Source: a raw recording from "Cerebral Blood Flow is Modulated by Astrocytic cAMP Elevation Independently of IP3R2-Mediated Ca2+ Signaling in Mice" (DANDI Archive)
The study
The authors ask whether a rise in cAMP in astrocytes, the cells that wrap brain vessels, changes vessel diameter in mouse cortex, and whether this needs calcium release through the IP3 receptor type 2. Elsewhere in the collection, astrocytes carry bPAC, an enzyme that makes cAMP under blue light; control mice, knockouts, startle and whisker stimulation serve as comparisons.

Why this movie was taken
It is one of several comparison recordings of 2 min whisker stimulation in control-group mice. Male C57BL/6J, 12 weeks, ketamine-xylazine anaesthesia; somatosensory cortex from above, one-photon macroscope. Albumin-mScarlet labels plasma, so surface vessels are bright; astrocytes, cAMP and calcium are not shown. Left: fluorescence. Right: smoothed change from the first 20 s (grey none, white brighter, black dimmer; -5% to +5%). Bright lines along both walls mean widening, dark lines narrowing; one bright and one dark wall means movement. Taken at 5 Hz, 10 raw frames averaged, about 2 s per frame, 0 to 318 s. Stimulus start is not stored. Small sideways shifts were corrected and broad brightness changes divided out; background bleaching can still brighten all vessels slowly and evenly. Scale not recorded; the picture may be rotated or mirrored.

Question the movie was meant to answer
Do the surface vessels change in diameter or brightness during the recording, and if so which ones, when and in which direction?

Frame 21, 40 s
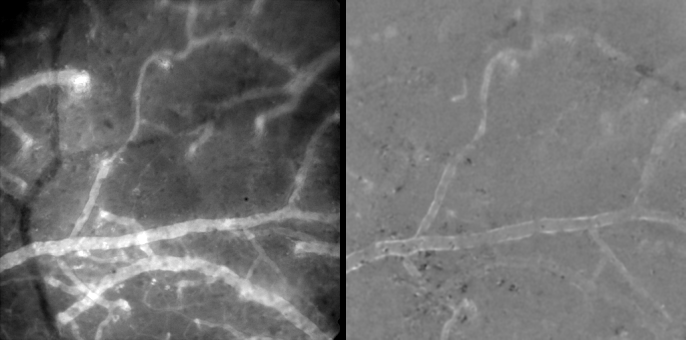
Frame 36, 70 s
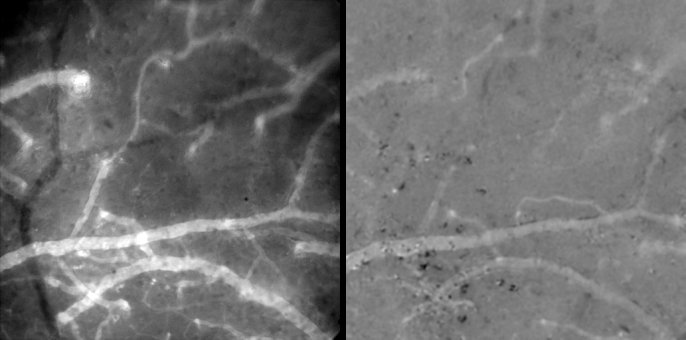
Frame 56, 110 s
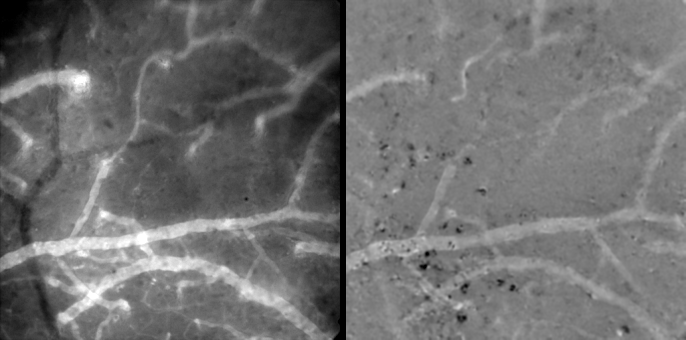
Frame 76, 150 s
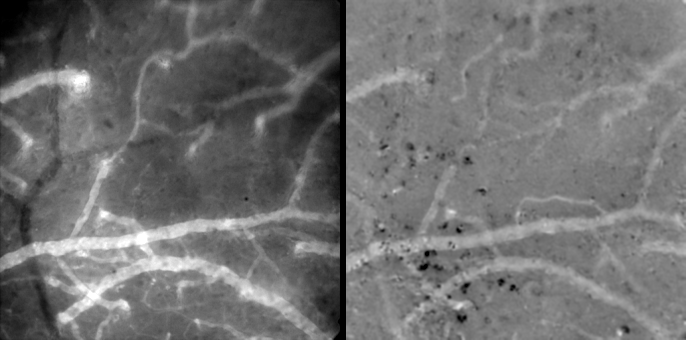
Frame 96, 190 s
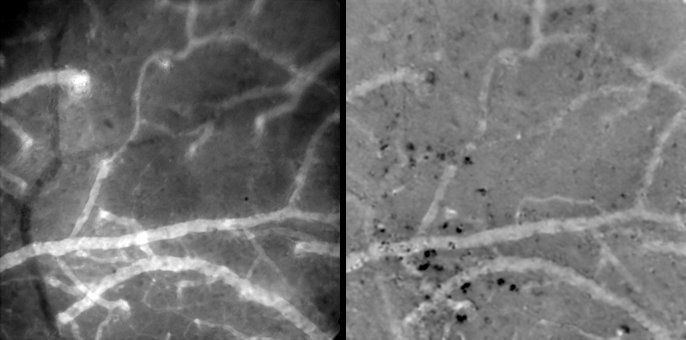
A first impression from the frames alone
A fine pial arch flips repeatedly between plasma-rich and red-cell-rich states within seconds. Seen: the arch is bright at 8, 70-72, 136, 150, 190, 254-262, 280, 290 and 318 s and absent at many times between (e.g. 44, 98-118, 144, 154-180, 198, 244, 270-272, 308-310 s), often with full on/off change in 2-4 s, while the trunk beside it stays filled. The states do not follow trunk calibre. Known: red cells exclude labelled plasma and can divide unevenly at branch points. Inference: two semi-stable states of red-cell entry (plasma skimming at the mouth) rather than dilation; brief stalls are the alternative. About 20 flips in 5 min in one surface vessel is not addressed by the study question.

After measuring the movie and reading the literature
Tiny brain vessel blinks as plasma slugs pass
A barely visible vessel on one anaesthetised mouse's brain lit up 20 times in five minutes, in 17 of the 20 from the same end first, probably because slugs of blood richer in plasma flowed through it, although red cells were not seen and a brief widening cannot be excluded.

What could not be tested comes first. Red cells were not seen, the vessel is too thin for its width to be measured, and raw 5 Hz frames were not available. The cause of the blinking is therefore inferred.

Blood plasma is labelled here, so a fine vessel looks bright when it carries much plasma and fades when red cells displace it. The first reader saw a thin arch above a large trunk switch on and off. This is correct. Its signal varies about 20 times more than the same curve in vessel-free tissue, the cited times check out with one intermediate (308 s), and there are 20 bright episodes of 2-14 s. Two levels fit better than one, but three fit as well.

The reading as two semi-stable states set at a mouth on the trunk is not supported. Brightness enters at the left, where a broad spot suggests a vessel rising from depth, and reaches the right-hand contact with the trunk last. The left leads in 16 of 16 windows of 20 s, against 7-10 of 16 on shifted tissue curves, and in 17 of 20 episodes. Three episodes go the other way; rises show it (14 of 17), falls alone do not reach significance (12 of 17, p 0.07). The delay is about 0.8 s. Averaging ten raw frames limits this timing but cannot make one end lead. At the right the arch probably crosses or joins the trunk.

The arch does not follow the trunk's calibre. A vessel and tissue patch about 100 px away peaks 2 s earlier, beyond chance for the whole field: 16 of 18 patch surges are followed by a bright arch (base 56%), and the patch is high before 15 of 20 arch onsets (base 52%, p 0.03). A shared or upstream source is likely but untested, and rests on one pair in one movie.

The best explanation is that plasma-rich slugs formed upstream are carried through the arch (about 0.65). The dark arch is not provably darker than its surroundings, so a travelling widening remains possible (about 0.2).

Directed flicker is clear in one of four other movies (two of three segments), marginal in a second and absent in two.

The source paper could not be read; its record does not mention this. The nearest paper opened, PMC3935927, shows travelling plasma gaps in human retina. Left as new is the slow, directed form in a cortical surface vessel. It is a new case of a known kind.

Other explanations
1. Two semi-stable states of red-cell entry at a mouth on the trunk (first reader): 0.1. For: modest bimodality; a short link to the trunk at the left spot, about (178,228), is not excluded (weak correlation). Against: right-hand contact lights last; distant tissue leads; autocorrelation 0.07 at 4 s, no long dwell. 2. Widening, or opening and closing, of the arch or its feeder: 0.2. For: dark state equals background; shared territory signal; a slow common rhythm (largest, but broad, bin 0.044 Hz in both arch and trunk width); a dilation wave could also travel. Against: trunk walls do not follow; rises and falls travel the same way. Not separable without resolved diameter. 3. Stalls: 0.03 as main cause; a stalled vessel should hold its brightness; flow speed was not measured within episodes. 4. Motion, focus, display, bleaching or frame averaging: 0.02. Averaging 10 raw frames and registration treat both ends alike and gave no direction on shifted curves (7-10 of 16). They limit the timing: a known 0.8 s shift was recovered as 0.61 s. Division by broad brightness may cause the negative haloes round arch and patch, and bleaching the slow rise; neither explains a thin line or a 2 s lead.

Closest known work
Nearest: PMC3935927 (opened, passages read): human retina, adaptive optics; plasma gaps and dark red-cell aggregate tails travel through capillaries and divide unevenly at branch points. Same: travelling plasma-rich and cell-rich stretches. Differs: species, organ, single cells resolved, faster events. Left as new: multi-second, one-directional brightness fronts in one thin surface vessel of mouse cortex seen by one-photon macroscope, with a distant patch leading by 2 s. PMC6750893 (opened): mouse cortex two-photon and simulation; unequal red-cell partitioning makes haematocrit uneven; says knowledge of temporal fluctuations remains limited. Differs: time-averaged, capillary bed. PMC9270315 (opened) and PMC11757897 (opened): theory of self-sustained oscillations and multiple equilibria. PMC10495839 (opened): mouse cortical capillary stalls, mostly <8 s; similar time scale, but arrest. PMC6516827 (opened): mouse retina, haematocrit spread assigned to plasma skimming. PMC9606131 (opened): the plasma label; red cells are dark stripes. PMC10487464 (opened): same label and macroscope; passages read report arteriole diameter only.

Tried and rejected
Dark state below tissue level as proof of red-cell filling: a dip is visible in the mean profile, but control curves give equal offsets; rejected. Link with trunk width and walls: none beyond the crossing. Periodicity: weak, autocorrelation at most 0.15 near 22 s. Local bistability: not established. Automatic search for such vessels in all movies: also picks artery walls, so no rate is claimed. Direction in other hand-picked segments: absent in 7 of 10. Stimulus link: untestable, onset not stored. Raw 5 Hz data not available.

